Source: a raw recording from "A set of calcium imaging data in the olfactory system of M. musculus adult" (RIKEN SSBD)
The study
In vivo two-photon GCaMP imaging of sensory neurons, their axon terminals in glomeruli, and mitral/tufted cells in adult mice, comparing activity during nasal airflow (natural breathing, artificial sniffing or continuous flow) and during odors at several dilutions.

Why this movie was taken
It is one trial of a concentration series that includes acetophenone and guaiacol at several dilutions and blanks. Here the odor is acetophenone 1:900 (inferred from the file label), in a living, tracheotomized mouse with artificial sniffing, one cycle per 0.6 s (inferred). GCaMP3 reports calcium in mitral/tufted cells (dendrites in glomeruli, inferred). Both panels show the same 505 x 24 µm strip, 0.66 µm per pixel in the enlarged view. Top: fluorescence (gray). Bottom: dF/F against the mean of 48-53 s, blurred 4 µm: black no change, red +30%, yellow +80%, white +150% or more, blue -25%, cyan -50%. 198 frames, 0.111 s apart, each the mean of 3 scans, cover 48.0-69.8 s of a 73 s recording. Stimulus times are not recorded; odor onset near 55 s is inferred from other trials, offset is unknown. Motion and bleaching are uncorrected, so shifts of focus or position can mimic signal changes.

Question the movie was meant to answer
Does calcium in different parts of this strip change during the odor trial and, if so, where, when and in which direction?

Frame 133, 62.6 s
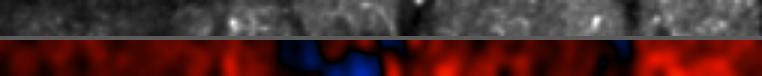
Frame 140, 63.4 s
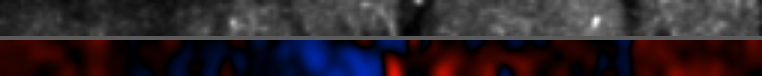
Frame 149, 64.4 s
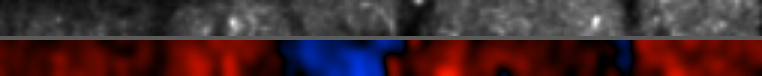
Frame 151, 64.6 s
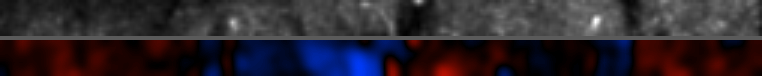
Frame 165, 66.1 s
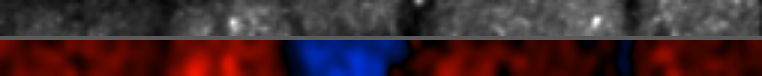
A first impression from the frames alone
Undershoot lasting more than six seconds, with a weakened sniff ripple, in the excited glomerulus only. Seen: after the excitation ends, calcium in these tufts falls about 10% below baseline by 63.4 s and stays 11-17% below from 65 s to the end, with no recovery. The low area covers almost the same footprint as the excitation, while tissue on both sides is above baseline. The sniff ripple is about a third of its pre-odor size. Known: GCaMP3 decay is far too fast to hold a loss this long. Inference: the glomerulus is left with lower tonic input and lower airflow gain, through adapted sensory axons, depleted transmitter, lingering local inhibition or afterhyperpolarisation. Losing both mean and rhythm fits reduced input or shunting better than a simple downward offset. According to the summary, the 1:300 and 1:2700 trials repeat the undershoot and a blank does not. Post-odor depression is known in this pathway; the duration and the joint loss of mean and airflow gain are what merit a closer look.

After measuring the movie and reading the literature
Excited glomerulus goes quiet after odor ends
After about six seconds of strong excitation by an odor, one processing unit of a mouse's olfactory bulb stayed below its resting calcium level until the movie ended and followed the artificial sniffs only weakly, in all three trials with that odor.

What is missing comes first: the movies contain no input imaging, no pharmacology and no recovery, so the cause of this effect is untested. It comes from one mouse, one field and one trial per dose.

The observation holds. In the acetophenone 1:900 trial, the glomerulus between the dark seam and the main gap is below its pre-odor level by 63.3 s and stays about 14% below (colour scale, offset not removed) until the movie ends, without measurable recovery. Every post-odor sniff cycle measured lies below every pre-odor cycle. Its 0.6 s rhythm drops to about 0.3 of its former size, while the other four regions keep or increase theirs. Motion correction changes neither number, but neighbour bleed could exaggerate the ripple loss (ratio up to 0.49 in this trial).

The same glomerulus does this in 3 of 3 acetophenone trials, not in the blank, and only briefly in guaiacol. Its left neighbour, inhibited by acetophenone, is excited by guaiacol and then dips instead (-0.33, slowly recovering). The dip therefore goes with prior excitation rather than place. It is no rule: of eight strongly excited region-trials, four dip clearly, one marginally and three not at all in the window; none of the 17 others shows a comparable lasting dip.

The proposed mechanism is partly supported. Adapted sensory input is my preferred account (about 50%), in line with PMC4585128 and PMC8059884, but PMC8474650 assigns adaptation to the bulb. Odor inhibition of the neighbour also removes mean and rhythm together, and indicator nonlinearity couples them, so joint loss does not identify the cause. Depth does not scale with dose, and one guaiacol-excited region loses ripple while still above baseline.

One feature the reader missed: the leftover rhythm is displaced. It peaks earlier than at rest by 0.33, 0.22 and 0.17 cycle after 1:300, 1:900 and 1:2700, with non-zero intervals in 3 of 3 trials and no shift in blank or guaiacol. The guaiacol-depressed neighbour shows no shift, so this is not general. Lingering odor or inhibition trimming each cycle could explain it (inference).

Averaging three scans, excerpting the strip and the colour scale act on all regions alike and could not produce a region-specific fall; reversible photobleaching is not excluded. The source paper could not be opened. Post-odor depression is known; the nearest opened paper, PMC4585128, tests later odor responses. What is left as new is the joint loss of resting level and airflow rhythm with a phase shift in one glomerulus.

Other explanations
1. Local inhibition outlasting the odor, about 25%. Evidence for: in B during acetophenone, inhibition removes both mean (gray -0.41 to -0.50) and ripple (0.07-0.22), so joint loss does not separate shunting from lost input; an earlier peak could mean inhibition cutting each cycle short. Evidence against: inhibition in B ends within about a second when odor stops.

2. Afterhyperpolarisation or pump current in the tufts, about 10%. Evidence for: follows cells that were excited. Evidence against: a pure downward offset would not by itself remove most ripple, except through threshold and indicator supralinearity. Not tested.

3. GCaMP3 nonlinearity making the ripple loss a by-product of the lower mean: contributes. At gray mean near -0.25, B keeps about 0.6 of its ripple and C 0.2-0.45; nonlinearity should not move the phase.

4. Neighbour bleed in the averaged strip: can exaggerate the ripple loss (corrected ratios up to 0.65 at 30% bleed) but not the mean loss or the phase shift, which both grow or stay.

5. Motion, focus, bleaching, display, about 5%. Registration changes nothing; blank C is -0.008 with ratio 1.01. Pre-odor C/B across trials is 1.22, 1.40, 1.42, 1.36, 1.26 and C/D 1.29, 1.30, 1.42, 1.67, 1.40 (Acp300, Acp900, Acp2700, blank, Gua2700): no stepwise loss of C as lasting bleaching would give, but per-movie contrast floors make this test weak. Reversible photobleaching is not excluded. Averaging three scans (0.111 s) leaves 5.4 samples per sniff in every region equally; strip excerpting and colour scale cannot make one region fall as its neighbours rise.

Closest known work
Nearest: PMC4585128 (opened): 30 s of odor reduces later odor responses of M/T glomeruli for minutes, attributed to the periphery. Same: glomerular depression after odor. Differs: tests later odor responses; the passages read do not describe resting level or airflow ripple.

PMC8059884 (opened): glutamate and calcium on mitral/tufted dendrites; suppression nearly always with lower glutamate, adapted sensory input among proposed causes. Differs: suppression measured from odor onset to 0.5 s after offset.

PMC8474650 (opened): M/T glomeruli adapt more than sensory input; 438/500 return to baseline, 18/500 turn to suppression on repeats, 2/500 show an off increase then suppression. Differs: no sustained undershoot in the passages read.

PMC13116878 (opened): basal activity of each glomerulus depends partly on airflow-driven sensory firing, making a fall below rest plausible; its long-odor test is on minutes.

PMC3610170 (opened): habituation of sniff transients during odor. PMC6597857 (opened): suppression linked to single inhalations.

PMC4463813, PMC8982644 (abstracts only): mitral cell afterhyperpolarisation. Lecoq et al. 2009 (PMC6666444) could not be opened.

Left as new: resting level and airflow ripple of one glomerulus both depressed for seconds after odor, with the leftover ripple displaced in phase.

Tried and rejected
Motion as cause: registration, no change. General drop in airflow: neighbours' ripple kept or larger in acetophenone trials. Fixed-position fault: C is normal in blank and at the end of guaiacol, while B dips in guaiacol. Depth graded with dose: not seen. "Joint loss proves reduced input or shunting over other causes": not accepted, since odor inhibition of B removes both and nonlinearity couples them. Every strongly excited glomerulus dips: rejected, 4 of 8. Every depressed glomerulus shifts phase: rejected, B in guaiacol does not. Bleed as source of the phase shift: rejected; bleed as enhancer of ripple loss: accepted in part. Colour map alone: changes hue near -25%, so both panels were used.

